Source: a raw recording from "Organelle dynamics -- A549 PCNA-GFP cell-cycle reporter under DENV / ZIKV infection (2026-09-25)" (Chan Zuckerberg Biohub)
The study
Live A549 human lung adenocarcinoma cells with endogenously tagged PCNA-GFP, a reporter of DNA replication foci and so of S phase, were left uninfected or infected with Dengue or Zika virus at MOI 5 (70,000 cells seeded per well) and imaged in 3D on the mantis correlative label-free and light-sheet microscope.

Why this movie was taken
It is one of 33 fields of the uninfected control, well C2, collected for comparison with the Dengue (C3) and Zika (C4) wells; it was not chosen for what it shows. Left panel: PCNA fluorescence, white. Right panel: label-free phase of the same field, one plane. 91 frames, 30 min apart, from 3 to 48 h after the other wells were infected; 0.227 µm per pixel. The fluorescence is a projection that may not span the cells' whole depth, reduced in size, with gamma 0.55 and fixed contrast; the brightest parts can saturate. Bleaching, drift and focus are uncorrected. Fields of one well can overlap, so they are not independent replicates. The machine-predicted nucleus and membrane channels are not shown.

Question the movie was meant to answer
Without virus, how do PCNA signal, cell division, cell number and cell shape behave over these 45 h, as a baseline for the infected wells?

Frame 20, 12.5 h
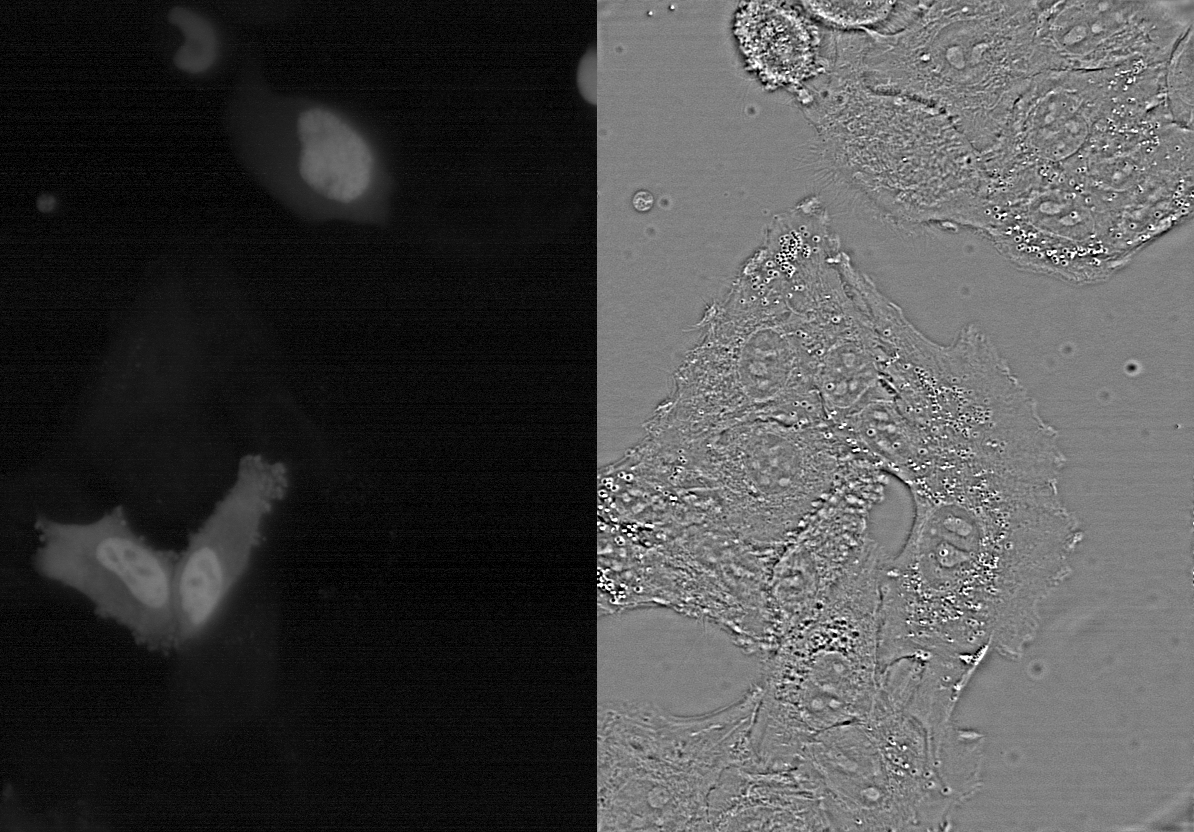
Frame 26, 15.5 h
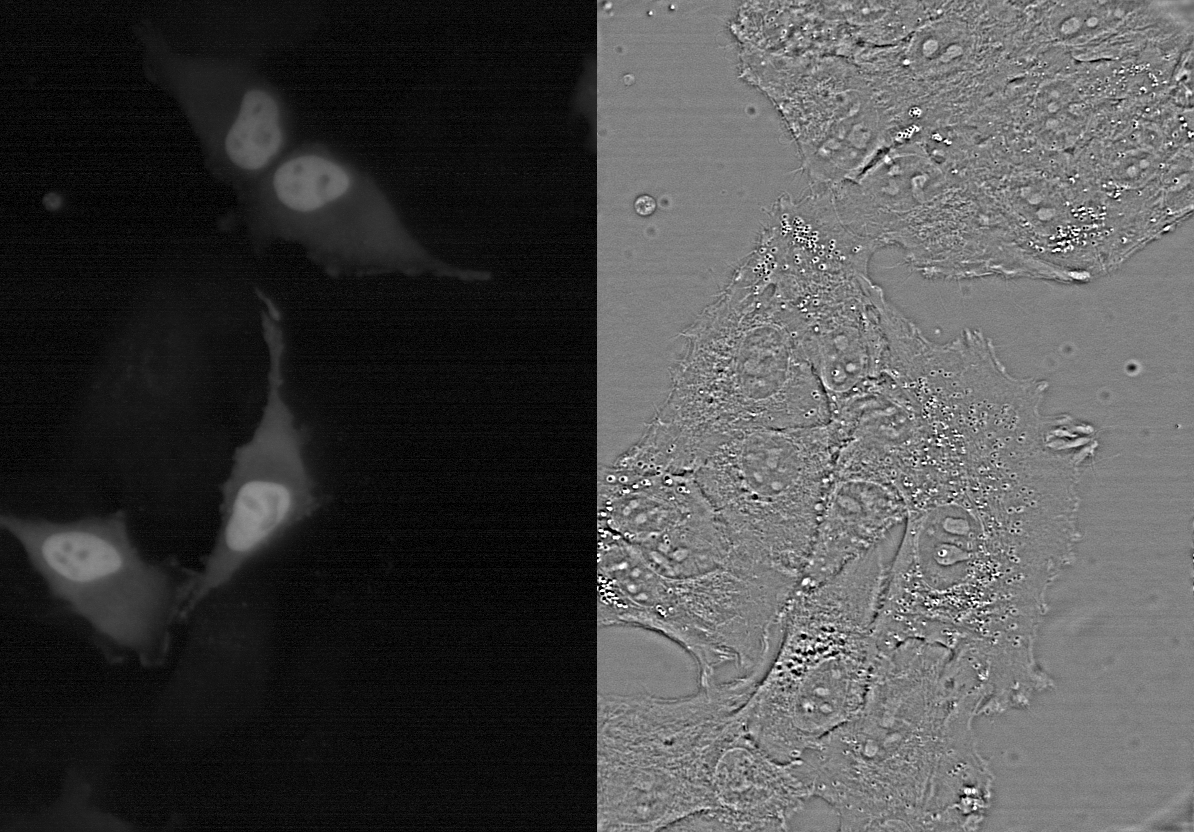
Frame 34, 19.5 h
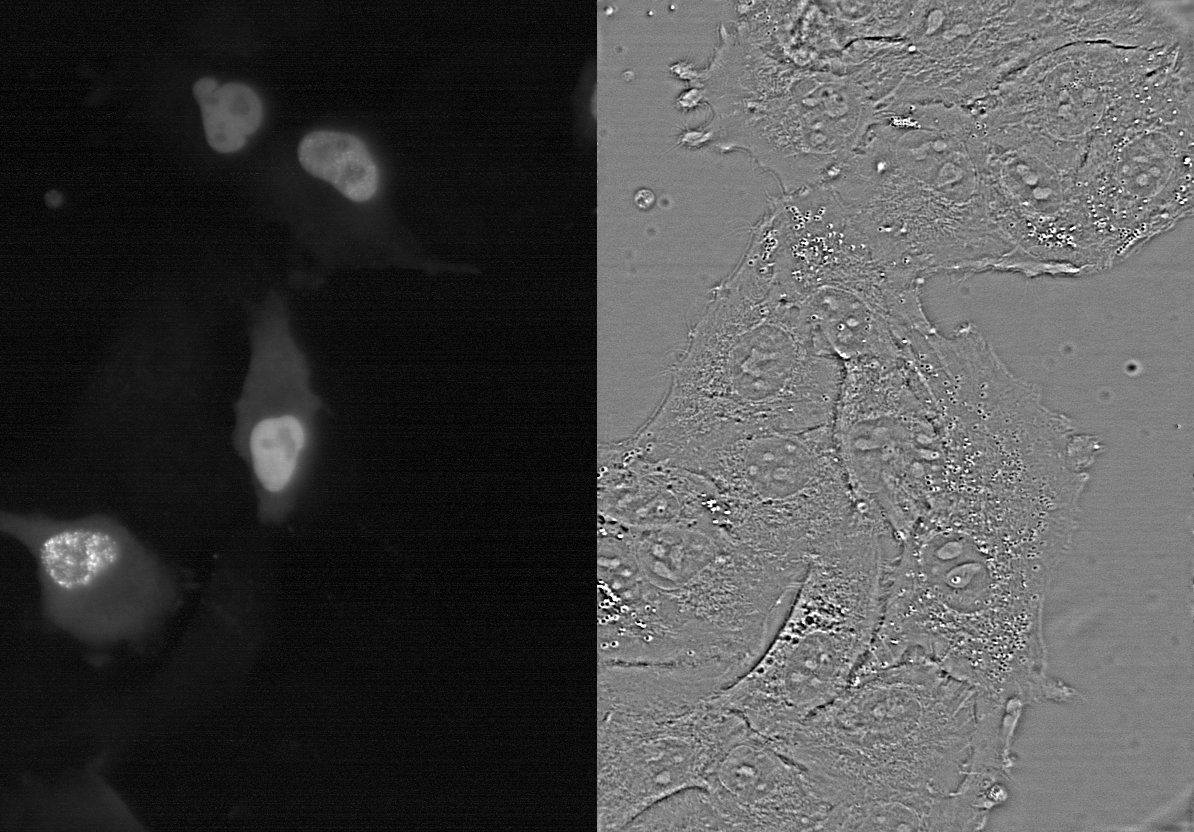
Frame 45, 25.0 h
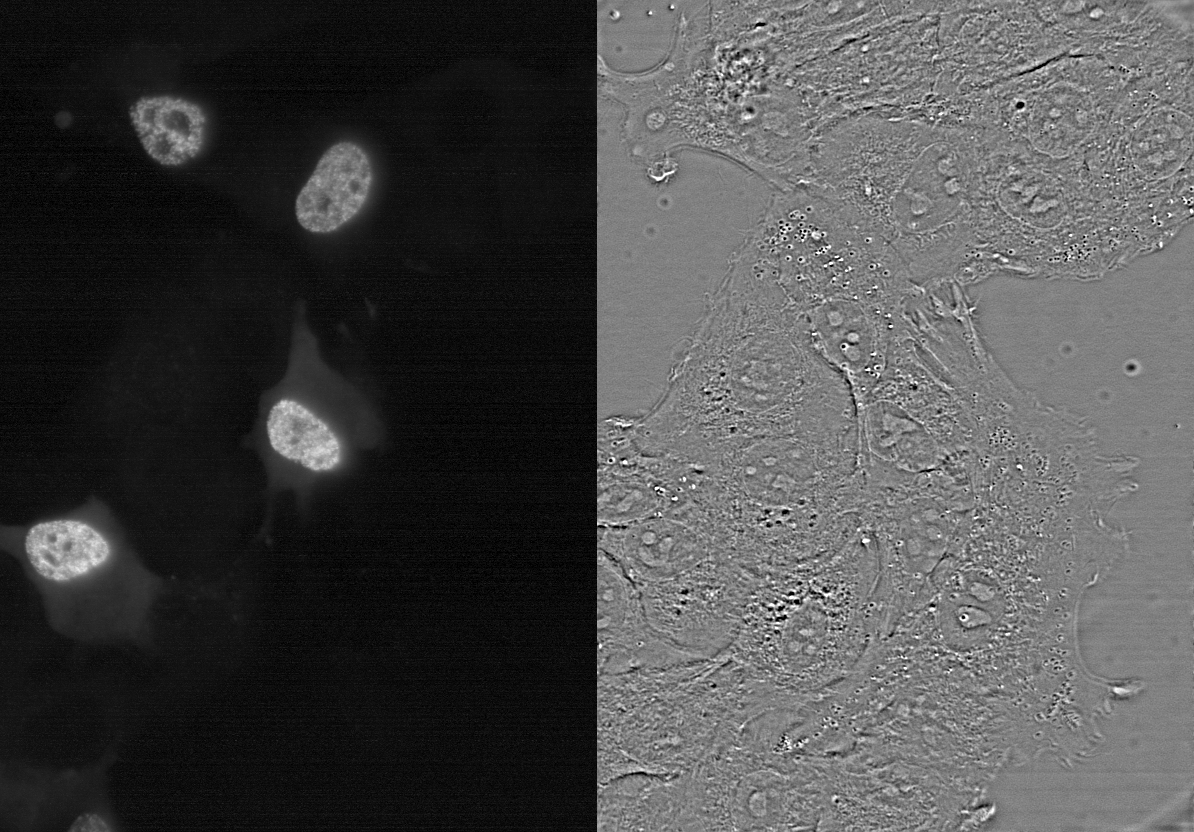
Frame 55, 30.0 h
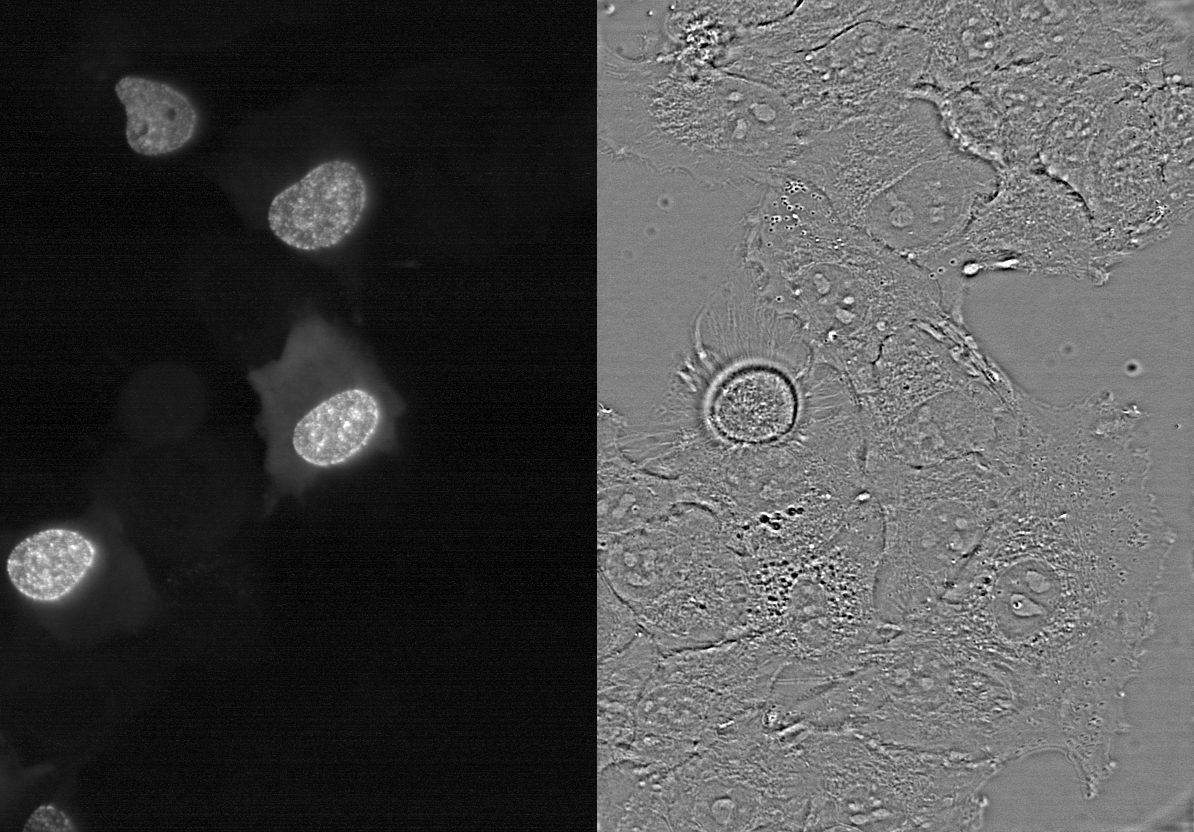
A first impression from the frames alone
The dead cell's granular heap stays with the lobed, slow-cycling cell, which may have engulfed or been deformed by it. Seen: after the granular cell blebs and loses its PCNA signal (13.0-14.5 h), its refractile heap does not float away. It remains at or beside the lobed nucleus from about 18 to 37 h as that cell shifts. The same cell has the most deformed nucleus, the longest G1 (tied), the longest S phase and the longest cycle, and its nucleus is deeply notched beside a curved refractile structure at 42.5 h. Established: epithelial cells can engulf dying neighbours, and ingested cells can displace nuclei and interfere with division. Inference: corpse uptake or pressure from the remnant, rather than intrinsic replication stress, could explain the lobing and the delay. The notes treat the death and the slow cell as unrelated. One cell only, and one phase plane cannot tell inside from on top.

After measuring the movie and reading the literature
Dead cell lingers beside, not inside, slow neighbour
The remains of one dead cell stay for over 30 hours near one slow-dividing cell with an odd-shaped nucleus, but they lie outside that cell when it rounds up and divides, and one cell in another field shows a similar odd nucleus and delay with no dead cell seen beside it.

A dim, granular cell in this uninfected field dies at 13 h: its GFP scatters into blebs, and by 14 h it is a blebbing ball. The first reader noticed a granular heap staying near a neighbour with a lobed nucleus and a slow cycle. The heap is real. It is visible to the end of the movie, and a faint GFP disc moves with it. That it is the dead cell is inferred, because contrast is lost between frames 23 and 24.

What cannot be tested comes first: with one phase plane, a fluorescence projection that may miss depth, and no membrane channel, contact from above is not excluded, and no exposed and unexposed groups can be compared.

The timing is broadly as claimed. The lobed cell is the slowest of four daughters: G1 about 11 h, foci about 16.5 h, division at about 30 h, against about 6.5, 15 and 27 h in its sister. But one unexposed cell has a G1 of about 10.5 h.

The proposed link is not supported. In the one division followed (frames 80-82), the cell draws in and its border is sharp in both panels. The heap lies outside it, and then outside both daughters. A projection can falsely place an object inside a cell, but less easily outside; only a thin, dim or out-of-range sheet of cytoplasm around the heap, or uptake followed by expulsion, would rescue engulfment. Pressure fits poorly. The nucleus first pinches at frames 27-32, with the heap centre 11-14 µm from its edge, and the mother's nucleus was already asymmetric before the death. Against my reading, the heap could touch the nuclear edge through much of S phase, the nucleus stays mildly concave there, and distance and shape show no significant relation (rho -0.38, p=0.11).

In field 0341, in the one sister pair timed, a daughter forms a dumbbell nucleus within 1.5 h of division and divides about 3 h after its round sister, with no corpse seen in the frames sampled. So a corpse is not needed for this kind of pattern, though there the delay is partly in S, and one pair cannot give a rate.

The likeliest account is a bystander remnant resting on, or in, the dim cell above. The lobing and delay then arise at or soon after mitosis; their cause is untested. Sister asymmetry from inherited damage is known in PCNA-tracked cells (PMC12176655), but no damage marker exists here. The crescent nucleus and vacuole of entosis (PMC10907354) are not seen around the heap. What is left as new is one anecdote without a shown effect.

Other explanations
1. Engulfed by the lobed cell: for, long proximity and projected overlap at frames 40-44. Against, outside at rounding and after division; no vacuole seen. Uptake with later expulsion is not excluded. About 4%.
2. Pressure or contact deforms the nucleus or slows the cell: for, the heap edge can touch the nuclear edge during S; mild concavity; slowest of 4. Against, lobing precedes closest approach by about 6-7 h; distance and shape show no significant relation, with the sign opposite to that expected. About 12% for any contribution.
3. Corpse taken into, or lying on, the dim neighbour above: for, at frames 77-84 it lies within an outline of that cell and fades. Inside and on top look the same. About 35%; compatible with the bystander account.
4. Segregation error or inherited replication damage as the specific cause of lobing and delay: fits 2 of 2 lobed sisters timed (this field and 0341), but no marker; untested. About 35%; compatible with the bystander account.
5. The heap is another granular cell: the moving GFP disc and position argue against. About 10%.
Rivals 3 and 4 overlap with the main account, so these do not sum to 100%.

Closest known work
Nearest opened: PMC12176655 (passages), endogenous PCNA tracking in U-2 OS at 30 min steps. Same: sisters compared for G1 and S timing; replication stress or inherited damage raises asymmetry. Differs: unchallenged sisters there vary little, no corpses or lobed nuclei are discussed in the passages read, other cell line. Left over here: one anecdote of a corpse beside a lobed sister, with no shown effect.
PMC10907354 (opened, passages): entosis review; host nucleus crescent-shaped, inner cell in a large vacuole, cytokinesis can be blocked. Differs: no vacuole seen and a normal two-way division with the remnant outside.
PMC5505699 (not opened, abstract): mitosis-driven entosis in epithelial cells. Differs: the mitotic cell is not engulfed here.
PMC11390485 and PMC5712531 (not opened, abstracts): epithelial or other non-professional cells digest corpses; not shown here.

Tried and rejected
Automatic nuclear solidity across five fields failed: masks took in cytoplasm and foci; not used, so no population rate of lobing is given. First solidity tracks broke in late S and were replaced by a half-maximum mask. Automatic heap tracking drifted, so centres were placed by hand, without blinding. First overlay script failed, redone. GFP fragments in field 0168 were division products, including a small nucleus that later shows foci, not a corpse. Field 0002 has debris beside dividing cells, but those cells lack enough PCNA signal to time.

